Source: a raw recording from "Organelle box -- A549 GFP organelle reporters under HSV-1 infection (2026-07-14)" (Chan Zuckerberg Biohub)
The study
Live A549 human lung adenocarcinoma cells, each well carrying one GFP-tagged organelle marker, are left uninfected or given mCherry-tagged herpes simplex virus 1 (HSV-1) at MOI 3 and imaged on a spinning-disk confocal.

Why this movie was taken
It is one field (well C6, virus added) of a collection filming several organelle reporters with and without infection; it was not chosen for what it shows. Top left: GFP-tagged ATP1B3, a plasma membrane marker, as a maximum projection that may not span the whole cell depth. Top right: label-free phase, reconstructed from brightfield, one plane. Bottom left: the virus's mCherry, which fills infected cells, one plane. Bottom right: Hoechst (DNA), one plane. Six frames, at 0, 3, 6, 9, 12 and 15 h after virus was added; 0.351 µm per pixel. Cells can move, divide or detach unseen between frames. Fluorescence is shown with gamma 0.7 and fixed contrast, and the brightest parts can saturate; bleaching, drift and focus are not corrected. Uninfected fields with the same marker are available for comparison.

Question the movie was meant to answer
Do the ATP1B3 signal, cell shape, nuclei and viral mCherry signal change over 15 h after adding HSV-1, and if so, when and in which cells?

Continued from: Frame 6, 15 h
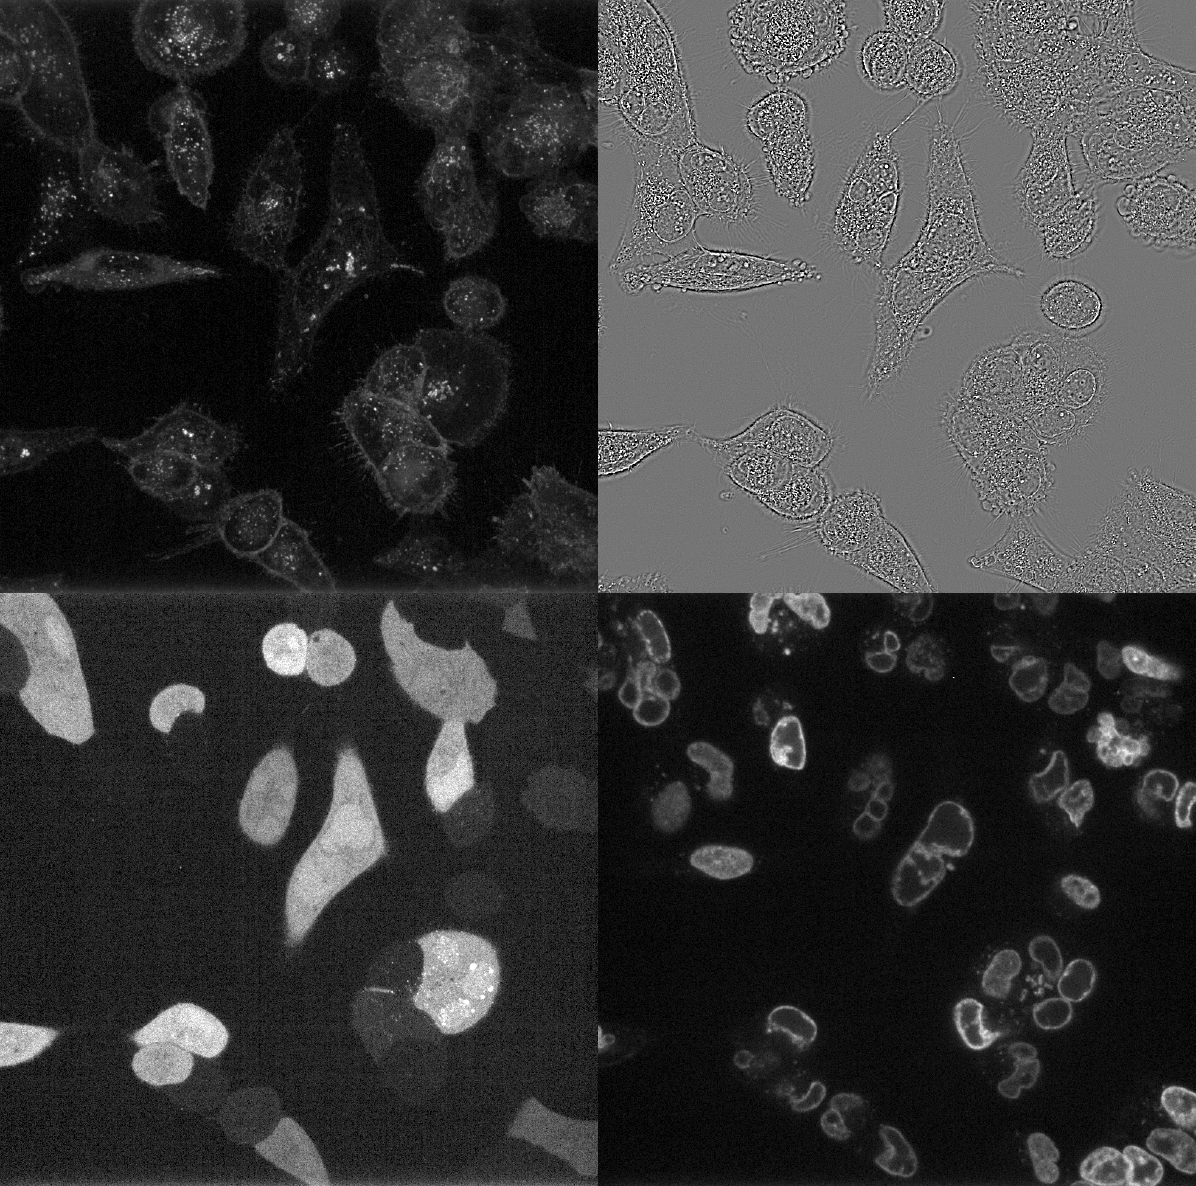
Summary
These A549 cells begin as spread, adherent islands, with ATP1B3 marking Na,K-ATPase subunits at contacts, free edges and perinuclear puncta. HSV-1 expresses its genes in the nucleus and is known from other work to build replication compartments there, displacing host chromatin (PMC6832731). At 0 h no cell shows mCherry, and at 3 h one shows a trace while cells close gaps. By 6 h two cells are clearly positive and a third barely so, and islands begin to pull apart. By 9 h about seven cell bodies express mCherry, retraction is widespread, and separate cells have probably fused into multinucleate bodies. By 12 h about ten are clearly positive and nine faint; by 15 h about two dozen cells are positive over a wide brightness range. Individual cells move from background to clear signal within 3 h. Many nuclei become rimmed or hollow. Cells round, bleb or remain spindle-shaped, while the strongest ATP1B3 contact is lost, surface haze fades, and puncta and some contact lines persist. Unequal initiation explains the staggered onset at least partly; later secondary spread is possible.

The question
All four signals change. Viral mCherry is absent at 0 h, a trace in one cell at 3 h, clear in two cells at 6 h, and increases in number and brightness through 15 h. Hollow nuclei rise from none at 0 h to about half of measurable nuclei at 15 h, including some mCherry-negative ones, against almost none in two uninfected fields. Cell cover falls from about 86% at 3 h to 62% at 15 h; two other infected fields also retract, whereas two uninfected fields become confluent. Retraction is thus associated with virus exposure, but it includes mCherry-negative cells, so which cells retract because they are themselves infected is unresolved. ATP1B3 surface haze falls to about a quarter of its starting level by 15 h, against 70 to 80% retained in the uninfected fields, in positive and negative cells alike; bleaching alone is therefore insufficient, but cell shape, focus and reduced surface supply are not separated. The comparison rests on a few fields.

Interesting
1. Nuclear changes can precede detectable mCherry. The blebbed cell attached to the rounded upper-left cell has a hollow nucleus at 12 h with mCherry at background, and only a trace at 15 h. Two blebbing cells turned faintly positive at 15 h, but a blebbed spindle did not. The reporter may lag infection. Confidence is moderate for nuclei, low for blebbing; early-protein ICP4 or ICP8 staining could test it.

2. Infected cells probably fuse. Two mononucleate upper-centre cells at 6 h are one mCherry-filled body at 9 h; its upper nucleus is already hollow while the lower hollows later and retains strands at 15 h. Nuclei from cells infected at different times would explain this. The lower-island and upper-right bodies look similar. Overlap is the alternative. Confidence is moderate; z-stacks, a membrane marker and frequent imaging would test it.

3. Compartment responses differ among infected cells. The lower-island body accumulates coarse mCherry puncta, whereas the upper-centre body gathers ATP1B3 into juxtanuclear clumps by 15 h. Lysosomal accumulation and endosome or Golgi reorganisation are possible. Confidence is low; LAMP1, Rab11 and Golgi co-labelling with frequent imaging would distinguish them.

